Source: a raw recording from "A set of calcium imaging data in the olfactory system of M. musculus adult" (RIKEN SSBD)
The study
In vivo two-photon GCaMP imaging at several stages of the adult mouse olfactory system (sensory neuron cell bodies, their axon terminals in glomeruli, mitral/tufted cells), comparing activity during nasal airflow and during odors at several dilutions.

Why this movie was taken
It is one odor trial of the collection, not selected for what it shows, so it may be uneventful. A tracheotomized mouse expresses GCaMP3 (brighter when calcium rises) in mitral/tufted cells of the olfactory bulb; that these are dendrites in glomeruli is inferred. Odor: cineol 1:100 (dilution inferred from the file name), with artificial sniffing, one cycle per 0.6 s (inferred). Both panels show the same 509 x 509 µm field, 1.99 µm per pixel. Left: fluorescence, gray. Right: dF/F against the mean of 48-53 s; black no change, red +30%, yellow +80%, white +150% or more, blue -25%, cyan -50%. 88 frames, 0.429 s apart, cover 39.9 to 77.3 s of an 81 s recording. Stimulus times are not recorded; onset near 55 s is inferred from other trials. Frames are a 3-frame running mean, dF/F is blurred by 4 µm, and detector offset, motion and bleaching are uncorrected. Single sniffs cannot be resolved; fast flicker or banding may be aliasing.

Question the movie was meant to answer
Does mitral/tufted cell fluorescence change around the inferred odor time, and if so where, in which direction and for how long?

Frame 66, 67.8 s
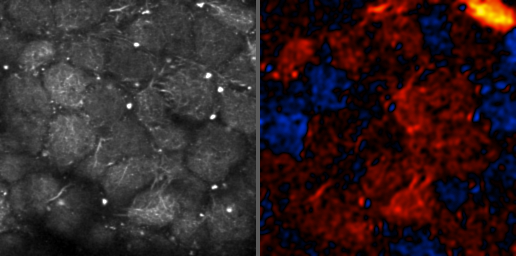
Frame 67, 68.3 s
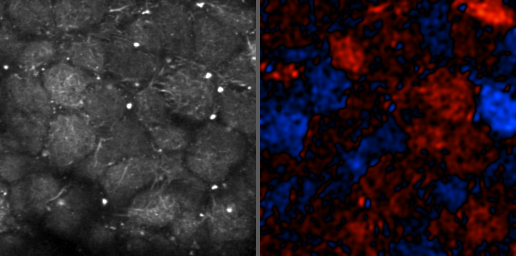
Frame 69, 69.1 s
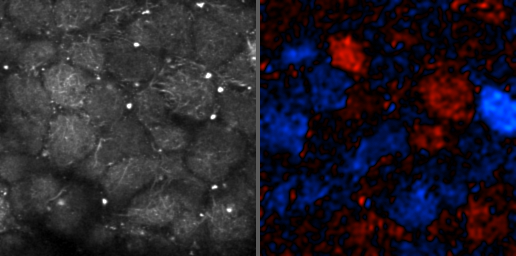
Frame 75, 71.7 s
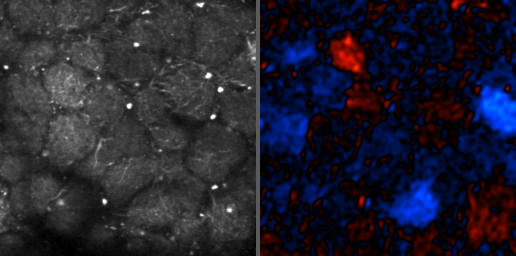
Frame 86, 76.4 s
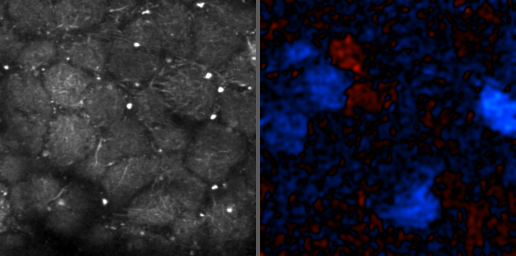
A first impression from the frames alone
A glomerulus silent during cineol switches on as the response collapses. Seen: the territory stays near baseline before and during the response, reaches about 10% at 67.8 s while other tufts are still falling, rises to about 20% by 68.7 s, then decays over many seconds to 10-14%. Its lower neighbor is weakly raised later and fades at 77.3 s. In the trial comparison in my notes, the same rise followed the collapse in both other cineol trials. Known: juxtaglomerular neurons that fire at odor offset have been reported (PMC3578271). Inference: this is a whole-tuft offset response. No dip preceded it, so simple rebound from visible suppression is not sufficient; masked excitation balanced by inhibition, or a mechanical or airflow change at valve closure, remain possible.

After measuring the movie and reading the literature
One olfactory glomerulus lights up when odor ends
In three of three cineol trials in one mouse, one of 28 measured patches of the olfactory bulb stayed nearly silent for about 12 seconds while others responded, then brightened by about 25% as they switched off; odor-off responses of this kind are already known, and the cause here is untested.

What cannot be tested here comes first. There are no blank trials, no other odor durations, no sensory-terminal images and no stimulus times, so odor offset as the trigger, and any mechanism, are inferred.

What is seen is firm but narrow: one glomerulus, three of three trials, one field, one mouse. While strongly driven glomeruli respond to cineol, this one changes by a few percent, like a quiet control. As they collapse near 67-68 s it brightens to 25-28%, then fades with a time constant of about 8-12 s. Its half-rise matches the adjacent responder's half-fall within a frame, though the running mean limits timing. The rise fills the glomerulus evenly, keeps and strengthens its fine texture, and its tiles outrank the rest of the field and every comparable pre-odor step. Among 14 weak or absent responders it is the only one above 5% after offset in all trials. The lower neighbour is not a second case: it responds during odor, and its later rise is about 5% and does not reliably fade.

Averaging could blur the onset by about a second but could not produce a rise lasting nine seconds; the excerpt hides full recovery. In-plane motion is small. Bright puncta dim across the transition, so a small axial shift is not excluded, but it would have to brighten one glomerulus alone.

The best reading is an OFF response of a mitral/tufted tuft, with release from inhibition the leading mechanism at about 45%. Two results count against it. Regions visibly reduced late in the odor, four of 28, do not rebound. And the post-odor map is not an inverse of the odor map: the correlation over 28 regions is about zero, and only three of 13 strong responders fall clearly below baseline in all trials. An earlier version of this report claimed partial inversion; that is withdrawn. The first reader's argument that no dip occurred is only partly secure: relative to one quiet control the target is 1-4% low late in the odor, and its low baseline fluctuation means suppression might not show. Suppressed sensory input, an airflow change at closure, and residual odor remain open.

The nearest paper opened, PMC13066794, reports distinct onset and offset populations in mitral/tufted dendrites of mouse glomeruli, anticorrelated at population level. PMC3578271 reports juxtaglomerular OFF cells whose latency tracks odor duration. What remains new is one clean example in a tracheotomized mouse given cineol, without the population inversion. The source paper was not found, so it may already plot this trace.

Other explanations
1. Peripheral cause: cineol suppresses these sensory neurons and input returns at removal. For: PMC8059884 finds M/T suppression nearly always accompanied by suppressed glutamate input. Against: no clear dip, which is weak evidence. Untested; about 20%.

2. Airflow or valve change at closure, including any sniff change (PMC3610170; artificial sniffing is inferred). For: no blanks, no stimulus times. Against: at most 5% at the presumed opening; lasts about 10 s; none of 13 other weak responders exceeds +5% in all trials. Not excluded; about 15%.

3. Residual or diluted odor exciting a high-affinity glomerulus masked at full strength. For: slow decay. Against: nothing as concentration rises at onset. About 8%.

4. Slow ON response with a fixed latency of about 12 s. Simultaneous half-times make it unlikely, but one duration cannot exclude it. About 4%.

5. Motion, focus, bleaching or processing artefact. In-plane shift changes at most about 0.15 px and texture is retained. Against my reading: seven of eight bright puncta dim by 4-22% across the transition in nearly every trial, from fading neighbouring light, calcium or a small axial shift; axial shift cannot be separated. It would have to brighten one glomerulus only. About 3%.

Remaining about 5%: mixtures or causes not listed.

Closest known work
Nearest: PMC13066794 (opened): two-photon GCaMP6f of M/T dendrites in glomeruli; distinct onset and offset populations, anticorrelated ON/OFF patterns, release of inhibition suggested. Same: compartment, sign, seconds-long time scale. Differs: awake, 5 s odors, many glomeruli and mice; cineole is in its wider odor list but not among the four odors of the mouse OFF analysis. Its population anticorrelation is not reproduced here (Spearman -0.07). Left as new: only an example in a tracheotomized mouse with cineol.

PMC3578271 (opened): juxtaglomerular cells with OFF calcium responses whose latency follows odor duration; single cells, and it has the duration test missing here.

PMC6397952 (opened): M/T spiking selective for concentration decrements; not whole-glomerulus calcium.

PMC8059884 (opened): suppressed M/T calcium with suppressed glutamate; bears on rival 1.

PMC3610170 (opened): apparent offset responses from sniff bursts in awake mice.

PMC7335155 (opened): sensory neuron antagonism in mixtures; no offset response in passages read.

PMC5719977 (opened): no match for offset terms.

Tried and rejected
Inverted post-odor map: I stated this in the first version and it failed (28 ROIs, Spearman -0.07; 3 of 13 strong ON responders below -10%); withdrawn. Lower neighbour as a second silent-then-ON glomerulus: rejected, it has an onset response. Upper-right tuft H: brief bump after offset, but also ON responses, variable, so not purely OFF. Bottom-center F: a slowly decaying ON responder.

Artefacts: duplicate frames none, saturation 0.1%; drift at offset small. The 3-frame mean blurs timing by about a second but cannot create a rise lasting 9 s. The 4 µm dF/F blur is not the source, since the gray panel, not made from dF/F, shows the rise. Baseline choice is not the source: fluorescence at 40-48 s was +0.5 to +1.7%. The excerpt ends at 77.3 s, so full recovery is unseen and decay constants are extrapolated. Detector offset not subtracted makes true dF/F uncertain in size. Neighbour light falls as the target rises, so scatter cannot make the rise but can hide a dip.

